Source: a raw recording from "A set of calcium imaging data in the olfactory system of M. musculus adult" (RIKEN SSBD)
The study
In vivo two-photon GCaMP imaging of the adult mouse olfactory system (sensory neuron cell bodies, their axon terminals in glomeruli, mitral/tufted cells), comparing activity during nasal airflow and during odors at several dilutions.

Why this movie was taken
It is one trial of many, not chosen for what it shows, and may be uneventful. A tracheotomized mouse expresses the calcium sensor GCaMP3 in olfactory bulb mitral/tufted cells; that these are dendrites in glomeruli is inferred. Odor: guaiacol 1:1000 (inferred from the file label), given for 12 s; onset near 55 s is inferred from sampled trials of the series, not recorded. Artificial sniffing, one cycle per 0.6 s (inferred). Both panels show the same 414 x 24 µm strip, 0.66 µm per pixel, enlarged 3x. Top: fluorescence (gray). Bottom: dF/F against the 48-53 s mean, blurred: black no change, red +30%, yellow +80%, white +150% or more, blue -25%, cyan -50%. 256 frames, 0.109 s apart, each the mean of 3 scans, cover 48.0-75.8 s of an 81 s recording. No motion or bleaching correction, so movement or focus shifts can mimic signal.

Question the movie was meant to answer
Does fluorescence in the strip change around the odor exposure or with the sniff cycle, and if so where, when and in which direction?

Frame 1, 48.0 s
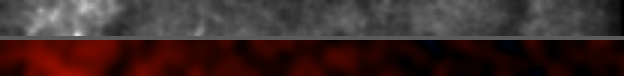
The strip probably crosses several glomeruli of the olfactory bulb, the knots of neuropil where sensory axons sharing one odorant receptor release glutamate onto mitral and tufted cell dendrites. Depolarized dendrites admit calcium through voltage-gated channels and NMDA receptors, and GCaMP3 brightens as it binds that calcium, lagging behind spiking and smoothing it over a few hundred milliseconds. Periglomerular and other local interneurons inhibit the same dendrites, so an input can raise or lower their calcium. In other work, airflow alone drives sensory axons in about half of glomeruli and mitral/tufted dendrites in more, partly by mechanical stimulation (PMC13116878), so sniffing can pace glomeruli without odor. Here the tracheotomy separates breathing from the imposed 0.6 s sniffs, and guaiacol, expected near 55 s, tests how odor adds to or suppresses that drive.

For now the dendrites should be in their pre-odor state. The brightest patch, near one end, is about 65 µm wide, a plausible size for one glomerulus, with dimmer neuropil beyond it broken by darker gaps that may be glomerular borders. That patch sits about 10–15% above its own 48–53 s mean and the middle about 5%, while the far neuropil is near zero, so its calcium may be fluctuating already, perhaps at a sniff peak. One frame cannot separate that from slow drift, bleaching or a focus shift.

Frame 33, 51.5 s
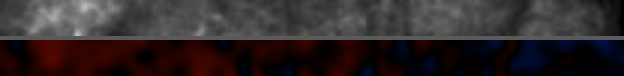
The dendrites of the putative bright glomerulus take up and lose calcium with every imposed sniff before any odor is expected, so nasal airflow is the likeliest drive. The patch swings between about +10% and −10% of its mean once every 0.6 s, with highs near 48.5, 49.2, 49.7, 50.4 and 50.9 s and lows between them. At 51.5 s it is at about +6%, climbing toward the next high.

The middle neuropil follows the same rhythm at about ±6%, only some 20 ms behind, so its glomeruli probably receive airflow-driven glutamate on nearly the same phase. The two parts of the far neuropil stay within a few percent of their means and show little or no sniff rhythm; their sensory neurons may carry receptors that respond poorly to airflow. That contrast also speaks against movement of the whole tissue, as does the neuropil texture, which holds its place to a fraction of a micrometer. Since GCaMP3 blurs fast calcium changes, the true calcium swings are probably sharper than these.

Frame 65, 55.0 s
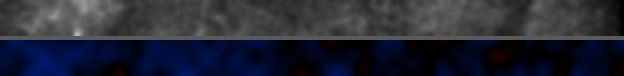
The mitral/tufted dendrites of the putative bright glomerulus and its middle neighbours keep following the airflow at a steady level; they are not losing calcium. The patch peaks about 8–11% above its 48–53 s mean near 51.6, 52.2, 52.8, 53.4, 54.0 and 54.5 s and sinks to about −10% near 51.9, 52.5, 53.1, 53.7, 54.3 and 54.9 s. The present value near −6% is simply the start of a new upswing. Averaged over whole sniffs, both regions stay within about 2% of their mean, so neither fading airflow drive, growing inhibition nor bleaching is needed.

The far neuropil again stays flat while its neighbours swing, which localizes the airflow drive to some glomeruli and makes a common focus movement a poor explanation. No guaiacol response is visible yet. This regular rhythm is the baseline against which one can be judged: an odor response should break its size or timing.

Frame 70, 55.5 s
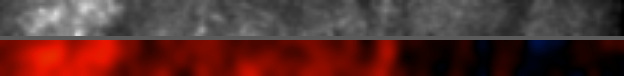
The dendrites in the putative bright glomerulus have probably just taken up a burst of calcium, climbing from about their 48–53 s mean at 55.4 s to nearly 30% above it one frame later. The middle neuropil rises with them by about 15%, and a narrow structure at its far border by about 20%, while the two far regions stay near their means. That abrupt limit and the steady texture favor local synaptic drive over a shift.

The last airflow-paced high, about 7% near 55.2 s, looked like those before it, and the next was due near 55.8 s. The new rise instead starts when the rhythm should be near its low, and it already exceeds every earlier high by more than a factor of two. Airflow alone had given no such step, so this is most likely the first guaiacol-laden sniff reaching the sensory neurons, which fits the expected onset. One frame is still thin evidence: the rise must persist or recur.

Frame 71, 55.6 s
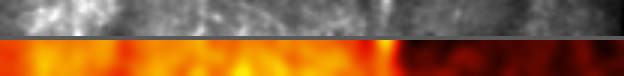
The dendrites of the putative bright glomerulus and the middle neuropil are now in a strong calcium rise, most likely the first guaiacol response. Within one frame the patch goes from nearly 30% to about 60% above its 48–53 s mean, while the middle jumps from about 15% to about 60%, with brighter spots above that. The rise has persisted and far exceeds the odor-free swings of about 10%, which answers my reservation about a single high frame.

The patch led by about a frame and the middle has caught up, perhaps because its sensory input arrived slightly later. The far neuropil reaches only about 10%, and the limit is abrupt, as expected where dendrites of differently tuned glomeruli abut. The active middle spans about 150 µm, or about 175 µm with the narrow structure at its border, probably more than one glomerulus. Steady texture and this sharp edge make a focus shift unlikely. Whether later sniffs renew the rise remains to be seen.

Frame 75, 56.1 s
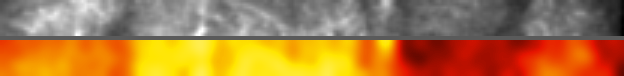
The dendrites are now separating into at least three time courses, probably because different glomeruli receive guaiacol-driven input of different strength and delay. The putative bright glomerulus peaks near 80% above its 48–53 s mean at 55.8 s and falls to about 55% by 56.1 s; the middle peaks near 100% at the same moment and falls to about 80%. Both lose a similar amount together, and the high came when the airflow rhythm predicted one, so this is most simply the pause between sniffs, now riding on odor drive. GCaMP3's decay keeps both well above baseline.

I treated the far neuropil as one weak region, but it divides: its outermost patch climbs steadily from about 10% to over 40% while the other two fall, and the neuropil beside the sharp border stays near 15–20%. That intervening low zone argues against scattered light from the middle, and favors a separate, later-recruited glomerulus. The texture holds its place. Whether the next sniff renews the first patch is still untested.

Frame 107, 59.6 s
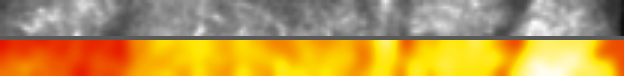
The dendrites now respond to guaiacol sniff by sniff. The second odor-laden sniff lifts the first patch to nearly 90% and the middle to about 125% at 56.3–56.4 s, above their first highs, and later sniffs renew both every 0.6 s with shrinking peaks: by 59.3 s the patch swings between about 30% and 65% and the middle between about 55% and 100%. Airflow therefore still gates release of odor-driven glutamate, while receptor adaptation or local inhibition probably trims it.

The far end is recruited over several sniffs. The outermost glomerulus exceeds 100% by 56.6 s and averages about 130–140% near 58 s, its core near 150%; the neighbour across the dark gap, which I treated as weak, passes 100% by 57.8 s. Weaker or slower sensory input, or odor building up in mucus, could cause this; other work finds such facilitating glutamate input in some glomeruli (PMC8059884). Once active, both swing with the sniff but half a cycle out of step, peaking when the first patch is low. They were nearly flat before odor, so tilting focus would not produce this; long latency or phasic inhibition could.

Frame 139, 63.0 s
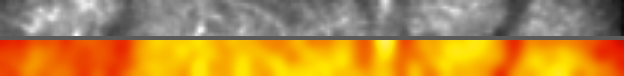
The outermost glomerulus's dendrites are losing calcium while guaiacol should still be present: averaged over sniffs they fall from about 115% to 75% above their 48–53 s mean. The middle eases from about 80% to 60% and the first patch from about 50% to 40%, while the neighbour across the dark gap holds near 75–80%. Glomeruli thus adapt at different rates, which makes fading odor delivery or uniform bleaching a poor sole explanation. Desensitizing receptors, depressed transmitter release or growing local inhibition could each act; in other work the glutamate reaching these dendrites itself adapts in some glomeruli and facilitates in others (PMC8059884).

Every sniff still refills the dendrites. The first patch swings between about 25% and 60% and the middle between about 45% and 90%, together, while the two late glomeruli swing by about 20% in the opposite phase. So airflow paces odor input throughout the exposure, and the late glomeruli either receive it about 0.3 s later or are inhibited when the others fire. The narrow structure at the sharp border swings with the middle and stays bright, perhaps a dendrite with its own input.

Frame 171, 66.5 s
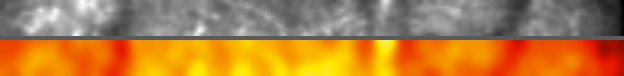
The guaiacol response is running down slowly while each sniff keeps renewing it. Averaged over sniffs, the outermost glomerulus falls from about 75% to about 55–60% above its 48–53 s mean and its neighbour across the dark gap from about 75% to about 65%. The middle eases from about 60% to the low 50s, and the first patch stays near 35–40%. Sensory neurons may be adapting, their terminals releasing less glutamate, or local inhibition building; calcium alone cannot rank these. The unequal losses argue against uniform bleaching or odor ending early.

The present moment exaggerates the late pair's loss: they are near a sniff low, at about 50–55%, while the first patch and the middle are near highs of about 55% and 70%. One third of a second earlier the order was reversed, with the late pair near 70% and the first patch near 25%. The narrow structure at the sharp border swings with the middle and still reaches about 100% at its brightest, so its drive persists.

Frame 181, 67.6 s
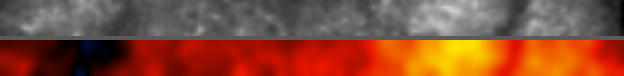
The first patch and the middle dendrites have probably begun to lose their guaiacol drive. The first patch falls from about 55% above its 48–53 s mean at 66.5 s to 20% at 66.9 s, refills to 50% at 67.1 s on schedule, then falls past its previous lows to about 5% by 67.6 s; the middle and the narrow border structure fall with it. This comes about 12 s after the first odor response, so it fits the end of the exposure.

The late glomeruli keep their opposite phase, the one beside the border going from 55% to nearly 70%, back to about 50%, then to 70%. The 0.6 s spacing fits airflow-paced input, with sensory delays or phasic inhibition probably setting the half-cycle offset. These two also started later, so a slower input is plausible. A sniff-locked focal tilt is a weak alternative, because they hardly moved with the sniff before odor. The next high, due near 67.7 s, should show whether odor drive has stopped.

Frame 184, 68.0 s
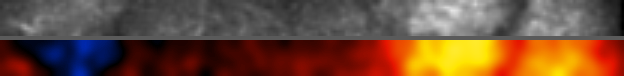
The first patch and the middle dendrites have lost their guaiacol drive, while the two late glomeruli stay active. The high due near 67.7 s fails. The first patch sinks from about 5% to about 5% below its 48–53 s mean, with its center near −10%, and the middle falls from above 20% to about 10%. This decline over several hundred milliseconds is compatible with calcium clearing from the dendrites without fresh entry, 12 s after the response began.

The missing sniff response is informative, because before odor airflow alone refilled this patch every 0.6 s. Desensitized sensory neurons or inhibition left over from the odor could silence it briefly. It lies no lower than ordinary pre-odor troughs, so suppression below its resting level is not shown.

The glomerulus beside the border instead climbs from about 65–70% to nearly 80%, skipping a trough, and the outermost gains about 10%. They may retain odor-bound receptors longer, or escape inhibition as the other glomeruli fall silent. Steady texture makes a large shift unlikely.

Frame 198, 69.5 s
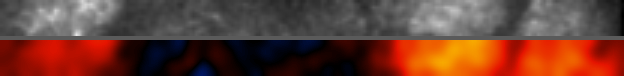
The first patch's dendrites return to airflow-paced calcium entry after guaiacol ends, but haltingly. They lie near −10% at 68.2 s, rise only to about +5% on the sniff near 68.4 s, fall back to −10% at 68.7 s, then jump above 20% at 68.9 s and again at 69.5 s. The lows match ordinary pre-odor troughs, so what stands out is one absent and one weak sniff response, perhaps through sensory desensitization or lingering inhibition that then lifts.

The glomerulus beside the border does the opposite: it surges to about 90% at 68.1 s, above anything in the last few sniffs of odor, before falling unevenly to about 55%. An offset boost like this could come from release of inhibition as its neighbours stop firing; in other work some juxtaglomerular neurons respond at odor offset (PMC3578271). The outermost declines from about 65% to 40%, and the middle has lost its odor response, ending near its mean or just below. The texture holds its place, which favors calcium over tissue movement.

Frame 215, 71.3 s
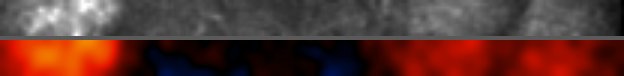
The first patch's dendrites now take up calcium with every imposed sniff, so nasal airflow is again the likeliest drive. Highs at 69.6, 70.1, 70.8 and 71.3 s fall 0.6 s apart, separated by clear lows, on the same schedule as before odor. They grow from about 30% to just over 40% above the 48–53 s mean, with the center higher, far beyond the pre-odor highs of about 10%. Recovery of desensitized sensory neurons or fading local inhibition could produce this rebound, and guaiacol lingering at low concentration could add to it.

The middle swings weakly in step, between about −8% and baseline, so its odor drive is gone. The two late glomeruli fall unevenly from about 40–55% to 20%, rising slightly when the first patch is low. About four seconds after expected odor end, this decline is too slow for GCaMP3 unloading alone; guaiacol lingering in mucus probably sustains input.

The whole first patch brightens and dims in place, and the middle with it, as calcium entry across each dendritic field would do; a small rhythmic focus movement cannot be excluded but is not needed.

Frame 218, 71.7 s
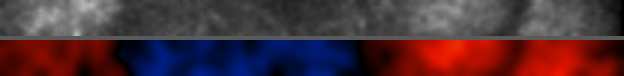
The first patch's dendrites are running down between sniffs, falling from just over 40% to about 12% above their 48–53 s mean in a third of a second. Calcium entry probably stops as airflow-driven glutamate release pauses, leaving pumps and buffers to clear the dendrites. The loss is small by 71.4 s and then steepens, as expected if some entry continued just past the peak. This speed is within reach of the sensor: purified GCaMP3 releases calcium at about 5 per second at 37 °C (PMC4630588), a half-time near 0.13 s, so no focus movement is needed to deepen the trough. The patch's bright spots dim in place, which argues against sideways movement.

The middle sinks with it, from near its mean to about −8%, the level of its earlier lows. The two late glomeruli instead creep from about 20% to 25%, again highest when the first patch is low. Delayed input or lateral inhibition could produce that lag, though their gain is small.

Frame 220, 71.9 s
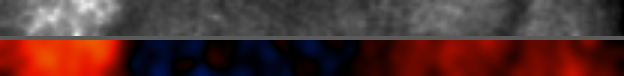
The first patch's dendrites have taken up calcium again on the next imposed sniff. They stay near 12% above their 48–53 s mean through 71.8 s, then jump to about 35% within one frame, 0.6 s after the last rise. Probably airflow drives many of this glomerulus's sensory axons to release glutamate nearly together, so calcium enters across the whole patch at once; bright spots regain intensity in place, and the rise stops sharply at the patch's edge.

The middle recovers only from about −8% to just below its mean, so airflow reaches it weakly. The two late glomeruli fall from nearly 25% to about 15%, already slipping at 71.8 s while the first patch is still flat. That order suggests they are unloading their own delayed input rather than being inhibited by the first patch's new burst, and fits a single focal tilt less well, though a one-frame lead in so small a change is weak evidence.

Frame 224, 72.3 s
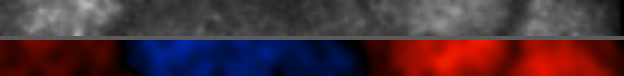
The late glomeruli's dendrites are probably receiving a delayed share of each imposed sniff, filling as the first patch empties. The first patch peaks just over 40% above its 48–53 s mean at 72.0 s, then drops to about 8% by 72.3 s as airflow-driven glutamate release presumably pauses. The two late glomeruli climb from about 15% to nearly 25%. The one beside the border is clearly up by 72.2 s, the outermost a frame later.

That high comes about 0.6 s after their last and nearly matches it, so their gain is regular, and their slow decline has nearly stalled over this sniff. Longer sensory latency, residual guaiacol or release from inhibition could set the lag, which is about half a sniff.

The middle sinks to about −8%. Sniff-locked focal tilt is a weak account of this repeated seesaw: the late pair was almost still before odor, when the first patch already swung with the sniff, so their present swing probably reports input that odor added.

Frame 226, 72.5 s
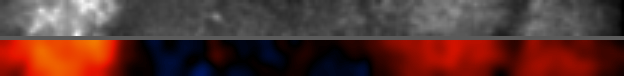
The first patch's dendrites are filling again on the next imposed sniff, probably because airflow makes its sensory axons release another near-synchronous pulse of glutamate. They climb from about 8% to 25% and then 40% above their 48–53 s mean, 0.6 s after the last rise and to nearly the same height, so the rebound that grew after odor seems to have levelled off. The earlier rise looked like a single-frame jump and this one takes two; a sniff lasts about five and a half frames, so sampling phase alone could explain that.

The middle recovers from about −8% to just below its mean, and a small bright process within it brightens more than its surroundings, perhaps a dendrite with its own airflow drive. The late pair barely drops at first, then falls from about 25% to about 20%, after the first patch has begun rising. The lead I noted at 71.9 s is not repeated, so inhibition by the first patch regains weight against independent unloading.

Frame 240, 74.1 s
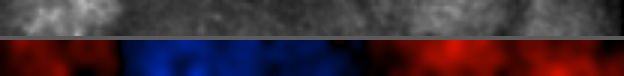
The first patch's dendrites keep loading and unloading calcium with the imposed sniff, so airflow-paced glutamate release is still the likeliest drive. They peak just under 40% above their 48–53 s mean near 73.2 and 73.7 s, with lows near 5–10% at 73.5 and 74.1 s, again about 0.6 s apart. These highs are within a few percent of the 40% at 72.5 s, so the post-odor response to airflow is holding rather than clearly easing.

The late pair still peaks when the first patch is low, but only near 20% at 73.5 s and 15–17% at 74.1 s, against nearly 25% at 72.3 s, and it drops to about 10% at 73.8 s. Its decline has therefore resumed, contrary to my 72.3 s remark that it had nearly stalled, as expected if lingering guaiacol is clearing.

The middle falls to about −8% at each first-patch low, and its small bright process fades with it. Both dim in place and in step with the airflow, which a weak remaining airflow drive can explain.

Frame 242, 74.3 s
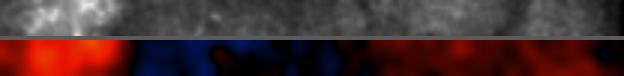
The first patch's dendrites take up calcium again on the next imposed sniff. They stay near 10% above their 48–53 s mean through 74.2 s, then jump to about 30% in one frame, on the 0.6 s schedule. Near-synchronous glutamate release from airflow-driven sensory axons is still the likeliest cause. This frame probably catches the upswing before its peak, so it cannot be compared with the earlier highs.

The late pair slips from about 15–17% to 13% while the first patch is nearly flat, then to about 10%. The lead seen at 71.9 s thus recurs, again favoring the late pair unloading its own delayed input over inhibition by the new burst, though each step is close to flicker.

The middle recovers from about −8% to −2%, and its small bright process brightens again, so a weak airflow drive still reaches it.

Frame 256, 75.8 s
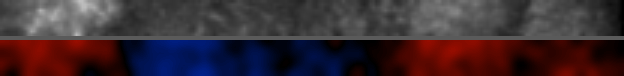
The first patch's dendrites still load and unload calcium with each imposed sniff as the movie ends, most likely because airflow keeps pacing glutamate release from their sensory axons. They reach just under 40% above their 48–53 s mean at 74.9 s and again at 75.6 s, with lows near 5–10% at 74.7 and 75.2 s and about 10% now. Eight seconds after the odor response ended, their airflow swing is steady and still clearly larger than before odor.

The middle swings in step from about −8% to just above baseline, on average a few percent below its pre-odor mean, so its airflow response remains weaker than before odor. The late pair still opposes them, mostly between 6% and 18%; its guaiacol response has almost cleared.

The odor-recruited rises, staggered by region, their slow decay and the first patch's airflow rhythm all stand firm. The late pair's opposite swing is real but its cause, delayed input or inhibition, remains open. Focus movement was not corrected, yet it fits poorly, because that pair hardly moved with the sniff before odor.

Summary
Odor receptor neurons of one type send their axons to the same glomerulus, where glutamate depolarizes mitral/tufted dendrites and local interneurons shape the response. Calcium entering these dendrites brightens GCaMP3. The strip probably crosses several glomeruli. Before odor (48–55 s), airflow already paced the putative bright glomerulus (about ±10%) and the middle (about ±6%) every 0.6 s, while the two far glomeruli were nearly flat. From 55.5 s guaiacol filled the first patch and the middle, which peaked on the second odor-laden sniff near 90% and 125%. The outermost glomerulus followed about 0.3 s later and its neighbour about 0.5 s later, building over several sniffs to about 130–140% (core near 150%) and 100%. Sniff-by-sniff refilling continued throughout the exposure on a slowly declining level, with the late pair half a cycle out of step. Near 67.5 s, 12 s after the response began, the first patch and middle lost their odor drive, while the neighbour surged to about 90% and the late pair then decayed over about eight seconds. From 68.9 s the first patch again rose with each sniff, to about 40%.

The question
Yes, on both counts. Fluorescence increases with the expected odor exposure: at 55.5–55.8 s in the first patch and middle, at 56.1 s in the outermost glomerulus, by 57.8 s in its neighbour. At 68.1 s the neighbour is near 90% while the first patch lies near −10%, no lower than its pre-odor troughs. Fluorescence also follows the sniff cycle before, during and after odor in the first patch and middle, and in the opposite phase in the late pair once odor has recruited it. The texture stays in place to a fraction of a micrometer, and the late pair's stillness before odor makes rhythmic focus movement a poor explanation, though focus is uncorrected. Three further guaiacol trials of the same series show the same order, phases and offset behaviour. Odor identity and timing are inferred, and without a blank or another odor guaiacol specificity is unproven.

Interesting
First, recruitment order and persistence differ: the first patch and middle start early and end promptly, whereas the late pair starts late and outlasts the odor. Receptor affinity, odor retention in mucus or inhibition could explain this; in other work the glutamate input itself can adapt, facilitate or outlast the odor, depending on the glomerulus (PMC8059884). Confidence is high in the pattern, low in the cause. Dilution series with imaging of sensory terminals would test it.

Second, after odor the first patch misses one sniff response and gives a weak one, then swings with airflow about 1.7 times as strongly as before, and it does so from a higher mean; the middle's swing is weaker than before. Desensitization followed by recovery, changing inhibition or residual odor could explain this. Confidence in the change is high, since the repeats agree. Blank trials and local GABA blockade would help find its cause.

Third, the late pair peaks when the first patch is low, and the glomerulus beside the border surges when odor drive to its neighbours stops. Delayed input could explain the phase; release from lateral inhibition could explain both. Confidence is high that these happen, low on mechanism. Changed sniff rates and an airflow pause would separate a fixed delay from inhibition.

